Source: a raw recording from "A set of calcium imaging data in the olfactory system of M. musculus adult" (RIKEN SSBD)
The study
In vivo two-photon GCaMP imaging of the adult mouse olfactory system (sensory neuron cell bodies, their axon terminals in olfactory bulb glomeruli, mitral/tufted cells), comparing activity during nasal airflow and during odors.

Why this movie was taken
It is one of several repeat trials at different airflow rates (files for 50, 100 and 200, probably mL/min) in the field "posterior1"; this is rate 200, trial 2. It shows olfactory sensory neuron axon terminals in glomeruli of a living mouse; GCaMP variant not recorded. Both panels show the same 509 x 509 µm field (1.99 µm per pixel). Left: fluorescence, fixed contrast, gamma 0.8, lightly smoothed. Right: dF/F against the mean of 0-9 s (4 µm blur, detector offset not subtracted): black no change, red +12%, yellow +32%, white +60% or more, blue -10%, cyan -20%. 104 frames, 0.429 s apart, 3-frame running mean, 0.0 to 44.2 s of a 45 s recording. Airflow times are not recorded; onset near 13 s is only inferred from other trials, offset unknown. No motion or bleaching correction. Single sniffs cannot be resolved; fast flicker or banding may be aliasing. Not chosen for its content; may be uneventful.

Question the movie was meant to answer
Does the calcium signal of sensory axon terminals change with nasal airflow, and if so, in which glomeruli, when and in what direction?

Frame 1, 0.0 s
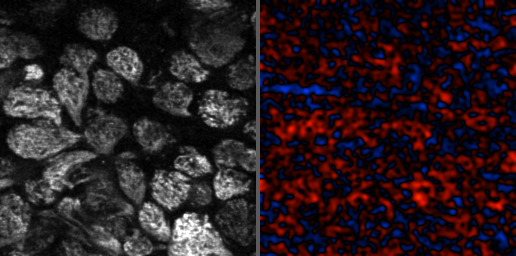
The olfactory sensory axons are at rest, before the inferred airflow onset, and no glomerulus stands out as active. Their GCaMP-filled terminals pack into roughly 30-40 glomeruli, separated by dark periglomerular territory where unlabelled juxtaglomerular cells probably sit. Several glomeruli taper into a tail, and fibre-like strands run between others, probably axon bundles entering from the nerve layer.

From other work, each glomerulus collects axons from neurons in the nose expressing the same odorant receptor. Spikes open presynaptic calcium channels, so terminal GCaMP reports input that drives glutamate release onto mitral and tufted cells, and local interneurons can suppress that calcium entry through GABA-B and D2 receptors. Many sensory neurons also respond to mechanical force, so airflow without added odor could excite some glomeruli. Lower calcium could follow from presynaptic inhibition or a loss of ongoing drive. The trial asks which glomeruli change, and in which direction.

Resting brightness differs severalfold between glomeruli, which could reflect indicator level, axon density, depth or tonic calcium, so it does not rank activity. The dF/F deviations are mostly within about 10%, and their speckles and horizontal bands cross glomerular borders, as expected from noise and shared fluctuation during scanning rather than receptor-specific input.

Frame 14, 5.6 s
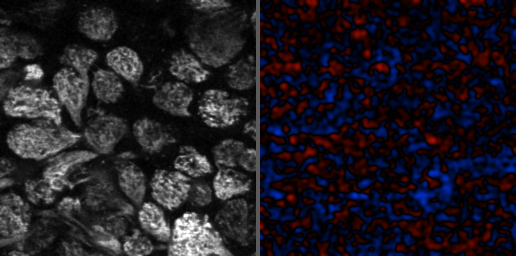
The sensory axon terminals stay close to rest, with no sharp calcium rise in any glomerulus. What changes is a weak sag: most glomeruli begin 2-4% above their baseline mean and lie about 1-2% below it by 5.6 s. Because that mean comes from 0-9 s, a slow decline would appear this way, whether from bleaching, slight focus drift or falling tonic calcium.

Two glomeruli follow the sag visibly, one round and coarse-textured in the lower centre, the other oval in the upper centre. Both lean positive through about 1.7 s and slightly negative by 4.7-5.6 s, but their whole swing is only about 4-6%, little more than that of their neighbours. A specific loss of spontaneous or breathing-related drive, or a gain of presynaptic inhibition, is therefore not established in either. The positive core and negative rim in the upper one are noise-sized; the tissue is essentially still in the plane of the image. All this precedes the inferred airflow onset, so it is baseline variability.

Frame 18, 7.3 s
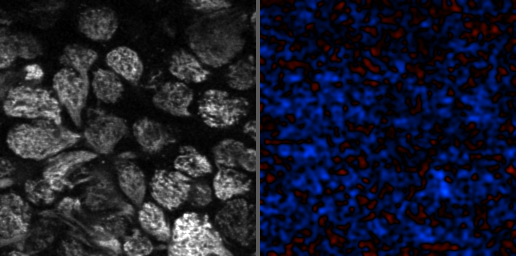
The sensory axon terminals still show no calcium rise. The slight sag noted earlier becomes a shared dip of about 2-4% below baseline in nearly all glomeruli, mostly reached between 5.6 and 6.4 s and then roughly holding to 7.3 s. It is faint in the dark tissue between glomeruli, where the constant detector background dilutes any change. A dip common to so many inputs is unlikely to reflect one receptor population. A small focus shift or changed blood absorption could dim all axons together, and a common fall in breathing-related drive is also possible; bleaching would have to be unusually stepwise.

The coarse-textured glomerulus in the lower centre is among the most negative, near 4%, but only slightly beyond its neighbours, so a separate loss of drive or presynaptic inhibition there is not supported. The upper oval glomerulus is barely below baseline, near 1%, with positive patches near one edge, which weakens any idea that its calcium is falling. All this still precedes the inferred airflow onset.

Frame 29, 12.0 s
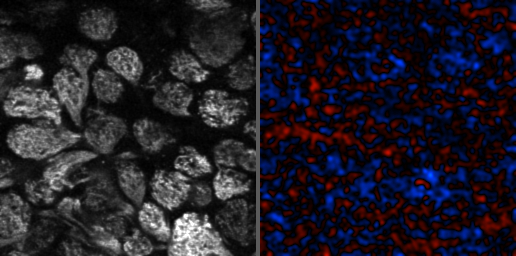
The sensory axons return to near baseline, still with no sustained calcium rise confined to a glomerulus. The shared dip lifts by 8.2-9.0 s, leaving small mixed deviations through 12.0 s. Its reversal argues against bleaching as the main cause; a brief focus, tissue or blood-absorption fluctuation fits better, though a short fall in common breathing-related drive remains possible.

The coarse-textured lower-centre glomerulus returns to baseline around 9.0 s and then drifts to about 2-3% below it by 11.2-12.0 s, with opposite signs side by side. The upper oval glomerulus has a positive spot at its lower margin at 9.0-9.4 s and a negative edge by 12.0 s. Its average stays within 2% of baseline, and the tissue moves by no more than about 0.1 µm in the image plane, so such patches are noise-sized rather than presynaptic inhibition, altered input or sideways displacement.

A weak positive strip at 11.2-12.0 s follows the upper part of the tapered glomerulus but continues into its neighbour, so it is not receptor-specific. Airflow onset is still inferred to lie ahead, making this a measure of baseline variability.

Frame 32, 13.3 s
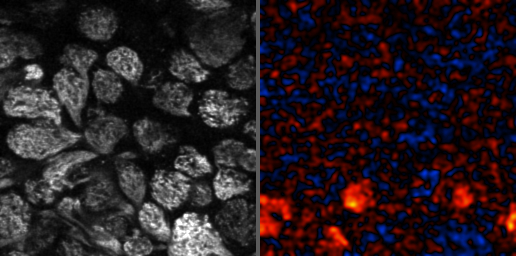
Sensory axons in a small subset of glomeruli begin taking up calcium, the first clear response of the trial and a close match to the inferred airflow onset. The field is still near baseline at 12.9 s. By 13.3 s, terminals rise roughly 8-11% in the dim fibrous glomerulus low in the field, the small dim one beside the coarse-textured glomerulus, and the large one at the left margin. A glomerulus cut by the right margin is slightly ahead, near 15%, and a smaller patch near the lower axon strands also rises.

Unlike the baseline fluctuations, these rises are abrupt and largely fill glomeruli while close neighbours stay flat and the tissue does not move, so displacement is unlikely. Frame averaging dilutes the earliest rise and slightly blurs its onset.

Sensory neurons sharing certain receptors are probably firing, opening presynaptic calcium channels. Mechanical sensitivity could explain this: airflow has been reported to drive sensory axons in about half of rodent glomeruli [PMC13116878]. Trace odorants carried by the flow could do so too. Weak negative patches elsewhere resemble baseline noise, so suppression is not established.

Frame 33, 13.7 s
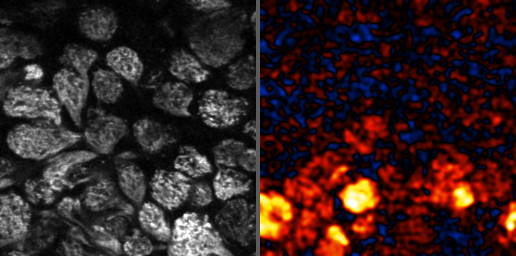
Sensory axons in the first-responding glomeruli keep loading calcium, and a second, weaker set joins them. Terminals in the dim fibrous glomerulus climb from about 10% to nearly 40%, strongest toward one lower edge, and it now brightens in the raw signal. The small one beside the coarse-textured glomerulus also nears 40%, the one cut by the right margin about 35%, and the left-margin one about 25-30%, the latter with a weakly responding core that may hold fewer active axons.

New rises of roughly 5-10% appear in the dim glomerulus above the fibrous one, the streaked and clustered ones between it and the left margin, the coarse-textured one, and the bright glomerulus above the small responder. These axons may have a higher threshold or fewer firing neurons, or may have started almost together and only now exceeded noise. The three-frame averaging also stretches the climb.

Most upper glomeruli stay near baseline, so the drive is selective, as expected if receptor identity sets sensitivity to airflow or trace odorants. Scattered negative patches there still do not establish inhibition.

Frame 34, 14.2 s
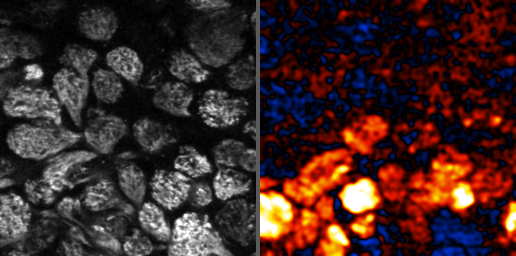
Sensory axons keep accumulating calcium, and recruitment now spreads across much of the lower half of the field. Terminals in the fibrous glomerulus, the left-margin one and the small responder reach about 45-60%, with much of each at the top of the display range. Their raw brightness is still climbing steeply, so loading has not finished. The left-margin core fills in too, so its earlier weak response was probably a lag or lower gain rather than a lack of active axons.

The second set strengthens to roughly 12-20% on average: the dim glomerulus above the fibrous one, the streaked, elongated one beside it, the bright one above the small responder, and the coarse-textured one. The neighbouring tapered glomerulus reaches about 10%. Several of these trail the first set by about a third of a second at half-rise, although the bright one above the small responder is hardly delayed. This graded order fits receptor populations of differing sensitivity, though indicator kinetics contribute.

Most upper glomeruli remain near baseline. The very bright glomerulus at the lower edge now dips by about 4% over a coherent patch, the best candidate yet for presynaptic inhibition or lost tonic drive; the tissue has not visibly shifted, so displacement is less likely.

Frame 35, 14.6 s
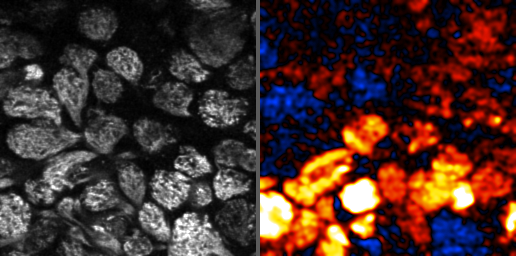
Sensory axons now show both directions of change: calcium keeps rising across the lower glomeruli while several others sink slightly below baseline. Terminals in the coarse-textured glomerulus and the bright one above the small responder reach about 22-27%, and the streaked and upper dim ones rise similarly. The tapered glomerulus and the one right of the small responder fill in at about 12-15%, and a mid-field glomerulus is newly recruited, unevenly. The three strongest are off scale in dF/F, but their raw signal above baseline still grows by roughly a quarter to a third, then stops climbing steeply, so sensory drive and calcium removal come near balance there about a second after onset.

The dip in the very bright lower-edge glomerulus persists and deepens slightly. Dips of about 4-5% now roughly fill the round dim glomerulus in the upper centre and the coarse one near the left margin. These glomerulus-shaped decreases appear while the tissue is still in register with its baseline position, so they are unlikely to be displacement. Periglomerular or short-axon cells recruited by active glomeruli may be limiting presynaptic calcium entry, though lost tonic firing could look the same.

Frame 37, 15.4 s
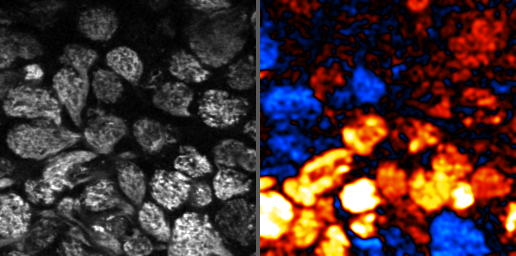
Sensory axons in the suppressed glomeruli keep losing calcium, while input to the strongest activated ones levels off. The very bright lower-edge glomerulus, the coarse one near the left margin and the round dim one in the upper centre deepen steadily to roughly 8-11% below baseline and now fill much of their outlines. A dim one at the upper left margin falls alike, and the oval glomerulus tapering toward mid-field joins more weakly, near 4%. This progressive, glomerulus-shaped fall strengthens the case for real suppression over tissue displacement.

The decline lags the abrupt excitation, as expected if interneurons driven by active glomeruli inhibit these terminals. However, fewer spikes in the nose, for instance if airflow displaces an ambient odorant, would also lower tonic calcium slowly through clearance and indicator unbinding.

Raw brightness is flat in the fibrous and left-margin terminals and already easing in the small responder, so drive and calcium removal are near balance or adaptation has begun. Slower inputs still load: the lobe beside the streaked glomerulus climbs from about 31% to 42%, a small glomerulus cut by the left edge from about 25% to 38%, and the mid-field one also rises. The large dim upper-right glomerulus stays weakly positive, a possible low-gain response.

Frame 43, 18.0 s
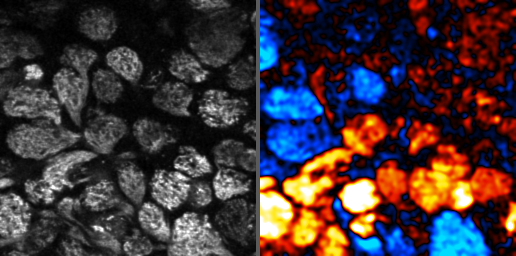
Sensory axons in the suppressed glomeruli keep losing calcium, gradually and without a sharp step, while several activated ones begin to relax. Terminals in the bright lower-edge glomerulus, the coarse one near the left margin and the one at the upper left margin reach roughly 13-17% below baseline. The oval glomerulus tapering toward mid-field, previously patchy, now fills as a unit at about 10%, and a small lower-edge glomerulus beside the axon strands dips too. The tissue shifts sideways by only about half a micrometre in this interval, too little to make glomerulus-wide falls of this size.

Raw signal above baseline drops by about 15-20% in the fibrous, left-margin and small-responder terminals, and the mid-field and streaked glomeruli also decline, possibly through receptor adaptation or presynaptic inhibition. The tapered glomerulus and those at the right barely change, and the small left-edge one keeps climbing, to about 47%, so the drop is not simply bleaching or focus drift.

From other work, GABA-B inhibition develops within hundreds of milliseconds. A fall lasting over three seconds therefore suggests inhibition that keeps building, or slow loss of tonic firing in the nose; this signal cannot separate them.

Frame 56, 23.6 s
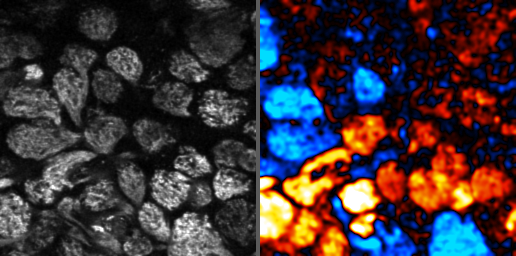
The sensory axons hold a sustained, two-directional state, and at its very end the first excited inputs start to fall. Calcium relaxes slowly in many activated terminals: the coarse-textured glomerulus eases from about 27% to 19%, the bright one above the small responder to about 10%, and the streaked one from about 22% to 14%. Raw brightness shows the off-scale fibrous and left-margin glomeruli relaxing too, by roughly a tenth before 23.2 s. The small left-edge glomerulus instead keeps loading, to about 55%. Such unequal change suggests receptor adaptation or presynaptic inhibition differing between inputs, rather than bleaching alone.

Suppressed axons reach their floor: the bright lower-edge terminals level near 18% below baseline from about 20 s, the coarse and upper-left ones near 17%, and the oval glomerulus near 13%. Persistent drive with steady inhibition, or lasting loss of tonic firing, would both fit.

Between about 23.2 and 23.6 s the glomerulus cut by the right margin drops by a fifth in raw brightness and the small responder by about a tenth, the first hint that the airflow drive is ending. The bright, coarse glomerulus at the right and the large upper-right one stay weakly positive, near 4-7%, as they have since soon after onset.

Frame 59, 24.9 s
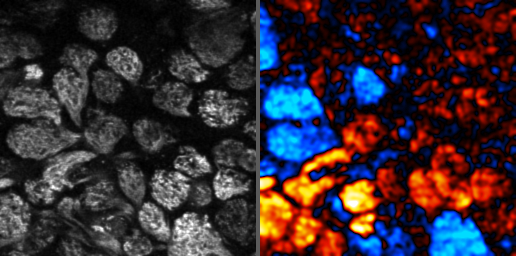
Sensory axons in the activated glomeruli shed calcium together, much faster than during the preceding slow relaxation, so excitatory drive has probably dropped. The decline, first hinted at 23.2-23.6 s, is unmistakable by 24.0 s and continues to 24.9 s. Fibrous terminals fall to about 35%, left-margin ones to about 25% and the small responder to about 20%. The dim glomerulus above the fibrous one drops to about 10%, the mid-field one to about 4%, and the tapered one breaks into weak patches. The lobe beside the streaked glomerulus still holds about 26%, and the small left-edge one starts to fall only at 24.9 s.

This near-simultaneous decay, about 10 s after the first responses, suggests the airflow has just ended. Calcium clearance and indicator unbinding would stretch the decay; abrupt adaptation is less likely across so many inputs.

Suppressed axons do not recover: the bright lower-edge, coarse left and oval glomeruli hold near 17%, 16% and 13% below baseline. That argues against bleaching or a simple focus shift. Inhibition outlasting its drive, or tonic firing not yet restored, could each explain the lag.

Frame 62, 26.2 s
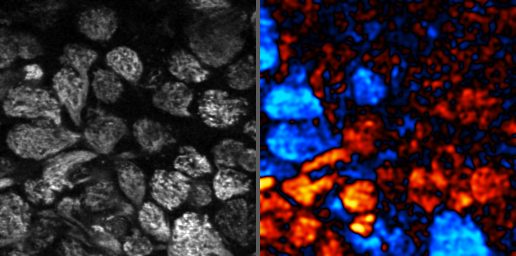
The activated sensory axons keep clearing calcium, at moderately different rates, which supports the idea that the airflow drive has dropped. Left-margin terminals fall from about 25% to 9% in 1.3 s and fibrous ones from about 34% to 18%. In raw brightness both had lost half their signal by about 25 s, so their time courses are similar, with the fibrous glomerulus only slightly later. The small patch beneath it and the lobe beside the streaked glomerulus are slower, still near 20-25%, and the small left-edge one keeps about 34%. The coarse-textured glomerulus nears 8%, and the one above the small responder breaks into patches. The glomerulus right of the small responder, which dropped by half with the others, now barely changes near 9%.

Slow terminals may receive continued firing after the flow drops or clear calcium differently; one indicator's kinetics would not easily give the full spread.

The suppressed axons begin to diverge: the round upper-centre glomerulus eases to about 11% below baseline and the oval one to about 10%, perhaps early release from inhibition or returning tonic firing. The coarse one near the left margin stays down near 15%, so recovery is slower than the loss of excitation.

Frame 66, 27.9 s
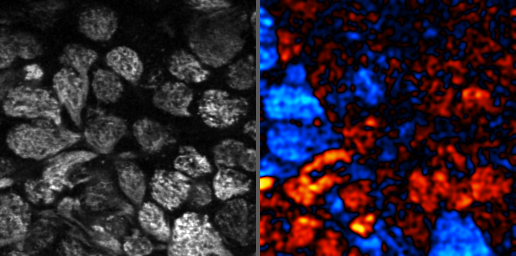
The excitatory response keeps draining from the sensory axons, and the suppressed terminals now begin to recover more broadly. Calcium in the fibrous glomerulus falls steadily from about 18% to 6% in 1.7 s, continuing one smooth decay since the drop, as expected of clearance after firing stops. The patch beneath the fibrous glomerulus drains more slowly, to about 18%, and the small left-edge one stalls near 33%.

The suppressed bright lower-edge terminals ease from roughly 15% to 11% below baseline, and the round upper-centre ones from 11% to 8%. The oval glomerulus and the one at the upper left margin also rise, while the coarse one near the left margin recovers only modestly, to about 13%. This gradual recovery, lagging the loss of excitation, fits either fading presynaptic inhibition or returning tonic firing, and further counts against bleaching. Against this trend, a small, very bright glomerulus beside the coarse left one sinks to about 9% below baseline, a late decrease that did not accompany the early suppression.

The coarse-textured glomerulus holds near 8%. The bright, coarse glomerulus at the right stays near 5% on average, so a brighter patch along its upper edge is a local fluctuation rather than a new response.

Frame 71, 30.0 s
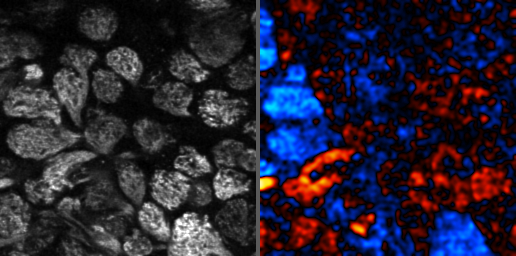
Excitation is nearly spent in most activated sensory axons, while a few inputs stay raised and suppression lifts only slowly. Calcium in the fibrous and left-margin glomeruli reaches baseline, the small responder falls to about 6%, and the coarse-textured glomerulus breaks into weak patches near 4% after about 28.8 s.

By contrast, the streaked glomerulus and its lobe keep about 7-12% on average, more along their bright limbs; the patch beneath the fibrous glomerulus holds about 10%, and the one right of the small responder about 7%. Terminals in the small left-edge glomerulus even edge back up to about 37%. Six seconds after the drop, its persistence probably exceeds indicator unbinding, suggesting continued firing in those neurons or slower calcium clearance.

Among suppressed axons, the round upper-centre glomerulus climbs to about 5% below baseline and becomes mixed, the bright lower-edge one and the oval one change little near 9-10%, and the coarse one near the left margin stays near 13%, so release is input-specific. The small, very bright glomerulus beside it remains about 10% down. The tapered glomerulus next to the coarse-textured one simply returns to baseline; there is no undershoot there.

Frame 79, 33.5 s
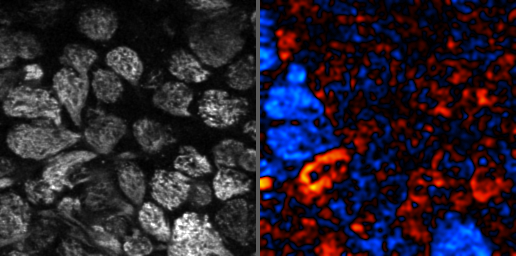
The sensory axons move slowly toward rest, and the first suppressed input completes its recovery. Calcium in the round upper-centre glomerulus returns from about 5% below baseline to within 1-2% by about 32-33 s, showing that its suppression is fully reversible within ten seconds of the drop. The coarse left glomerulus gains only a percent or so, and the oval and bright lower-edge ones stay near 8-9% below baseline. Such unequal recovery favors input-specific return of tonic firing or very long-lasting inhibition over one brief, shared presynaptic inhibition, though residual drift could contribute.

The last excitation fades: the patch beneath the fibrous glomerulus falls slightly to about 8%, and the small left-edge one from about 37% to 24%, so its neurons are probably quieting or its terminals slowly clearing calcium.

The streaked glomerulus does not fall further. After a minimum near 5% around 27 s it edges up to about 9%, while the lobe beside it fades to about 10%. Its raised limbs now close into a ring at one end around a flat core, but that core was already visible at 18 s, and the tissue stays in register to about 0.1 µm, so sideways displacement is a poor explanation. Slow return of firing in some of its axons or a small axial drift remain possible.

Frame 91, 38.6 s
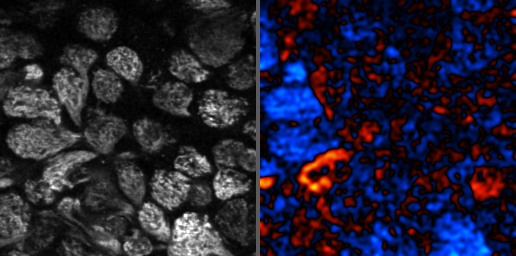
The sensory axons continue toward rest, leaving only a few inputs clearly raised. Weak excitation in the small responder and coarse-textured glomerulus is gone by 37.8-38.6 s. By contrast, terminals in the glomerulus right of the small responder stay about 6-9% up, filling most of its outline while neighbours fade. Fourteen seconds after the drop, indicator unbinding cannot explain this; their neurons may keep firing faster than at baseline, though slow axial drift remains possible. The small left-edge glomerulus eases to about 20%. The streaked one rises to about 12% around 35-37 s and falls back to about 8%, keeping its ring and flat core. The tissue's in-plane position is steady, so a still-active subset of axons or a focus change is likelier than sideways movement.

Suppression lifts slowly and unevenly. The coarse glomerulus near the left margin recovers from about 12% to 9% below baseline, the oval one eases slightly to about 7%, and the bright lower-edge one fluctuates near 9%. The round upper-centre glomerulus stays at baseline. The small, very bright glomerulus beside the coarse one is still about 12% down. A faint negative lean across many glomeruli after about 37 s resembles the earlier shared dip, so it is not new inhibition.

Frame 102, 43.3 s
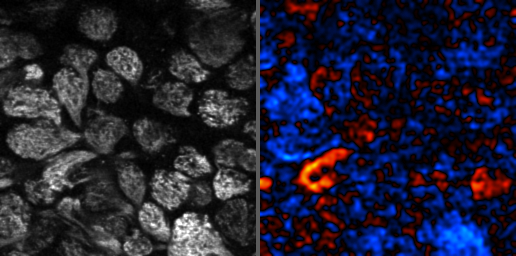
The sensory axons drift slowly toward rest, and by 43.3 s only a few inputs remain clearly displaced. Terminals in the streaked glomerulus average about 10% above baseline around a core that partly fills near 41.2-41.6 s and then reopens, while those right of the small responder stay near 6%. Twenty seconds after the drop, this suggests altered tonic firing or slow axial drift rather than indicator unbinding. The small left-edge glomerulus remains near 15-17%.

Suppression is still lifting in some inputs: the coarse glomerulus near the left margin reaches about 7% below baseline, and the oval and upper-left ones about 5%. The bright lower-edge terminals do not follow and end slightly deeper, near 11%. The small, very bright glomerulus beside the coarse one starts back from about 13% to 9% below baseline. Such divergence points to input-specific recovery, with one caution: a faint, widespread negative lean of 1-3% returns near 42.5 s, which supports some shared fluctuation or drift.

The oval glomerulus is most negative along its border with the raised streaked one. Blurring and noise can sharpen such a contrast, and no matching in-plane shift accompanies it.

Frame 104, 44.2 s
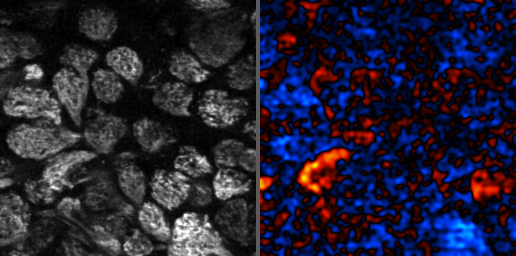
The sensory axons end the recording in the same incomplete recovery, with no new response. Terminals in the streaked glomerulus average about 10% above baseline, more along their limbs, those right of the small responder about 6%, and the small left-edge glomerulus nearly 20%. The bright lower-edge terminals still sit about 11% below baseline.

The oval glomerulus and the coarse one near the left margin become patchier, near 4-6% below baseline at 44.2 s, in line with their slow recovery over the preceding seconds. The small, very bright glomerulus beside the coarse one also rises, to about 5% below baseline. The negative rim where the oval glomerulus meets the streaked one fades as the streaked core partly refills, a change small enough to be fluctuation.

Overall, this trial supports glomerulus-specific excitation near the inferred airflow onset, with slower decreases elsewhere that recover at different rates. It cannot separate presynaptic inhibition from reduced firing in the nose, nor mechanical drive from trace odorants, and the lasting offsets may include axial drift.

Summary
Olfactory sensory neurons expressing the same receptor send axons to shared glomeruli, where spikes admit presynaptic calcium and drive transmitter release. Local interneurons can restrain that calcium entry. GCaMP reports the balance.

Until 12.9 s the axons stayed near baseline apart from shared fluctuations of a few percent. At 13.3 s, calcium rose abruptly in a few glomeruli: the dim fibrous one, the left-margin one, the small responder and one cut by the right margin. The strongest reached about 50-60% by 14.2-14.6 s, when raw brightness also peaked, and weaker inputs followed across the lower half of the field. From about 14.2-15.4 s, other glomeruli sank progressively, reaching roughly 10-17% below baseline by 18.0 s and 13-18% by 20-23 s. Many activated inputs relaxed slowly, but the small left-edge one kept loading.

From about 23.2-24.0 s most excited terminals lost calcium together, probably because airflow ended. The strongest were back near baseline by 30 s. Suppression lifted more slowly and unequally: the round upper-centre glomerulus recovered by about 33 s, the bright lower-edge one stayed about 11% down at 44.2 s. The streaked glomerulus, the one right of the small responder and the small left-edge one remained raised.

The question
Yes, terminal calcium changes, selectively and in both directions. Excitation begins at 13.3 s, is strong at 13.7-14.6 s in the fibrous, left-margin, right-margin and small-responder glomeruli, and ends from about 23.2-24.0 s. Decreases fill the bright lower-edge, oval, round upper-centre, coarse left and upper-left-margin glomeruli by 18.0 s. Many upper glomeruli change little.

Three other trials at this rate show the same excited and suppressed glomeruli, onset and offset, so the pattern is repeatable. In single trials at rates 100 and 50 the early excitation is similar but fades during the stimulus: left-margin terminals average about 51%, 31% and 0% at 21-23 s for rates 200, 100 and 50. Sustained drive thus seems to depend on flow. Flow times remain inferred, and none of these trials separates mechanical drive from trace odorants.

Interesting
1. Decreases build over seconds and outlast most excitation (15.4-44.2 s). At the lowest rate, the round upper-centre glomerulus stays about 15% down after the excitation has gone, which weakens the idea that ongoing input to these active glomeruli maintains the inhibition. Reduced tonic firing or long-lasting presynaptic inhibition remain possible; spontaneous and airflow-driven sensory spiking is reported to contribute to basal glomerular activity [PMC13116878]. I am confident of the decreases, not of their cause. Blocking GABA-B and D2 receptors while imaging sensory cell bodies in the nose would help separate these.

2. Inputs recover at different rates: fibrous terminals reach baseline by 30.0 s, while the small left-edge glomerulus keeps nearly 20% and the streaked one about 10% at 44.2 s. A small, very bright glomerulus on the left instead falls about 10% only after the drop. Slow left-edge decay and the late fall recur in the other trials at this rate, to varying degree. Neurons may keep firing, or terminals may clear calcium differently. Sideways movement is only about 0.5 µm, too small to explain these, but axial drift is not excluded. Confidence is moderate; brief nerve stimulation and longer, focus-tracked recordings could test this.

3. Excited glomeruli cluster in the lower half, and two of the strongest are dim at rest. Receptor-related mapping or low tonic calcium could contribute, but low baseline also inflates dF/F. Confidence is moderate for clustering, low for the brightness link. Mapping more fields and animals, with offset subtraction and a calcium-independent reference, would test both.

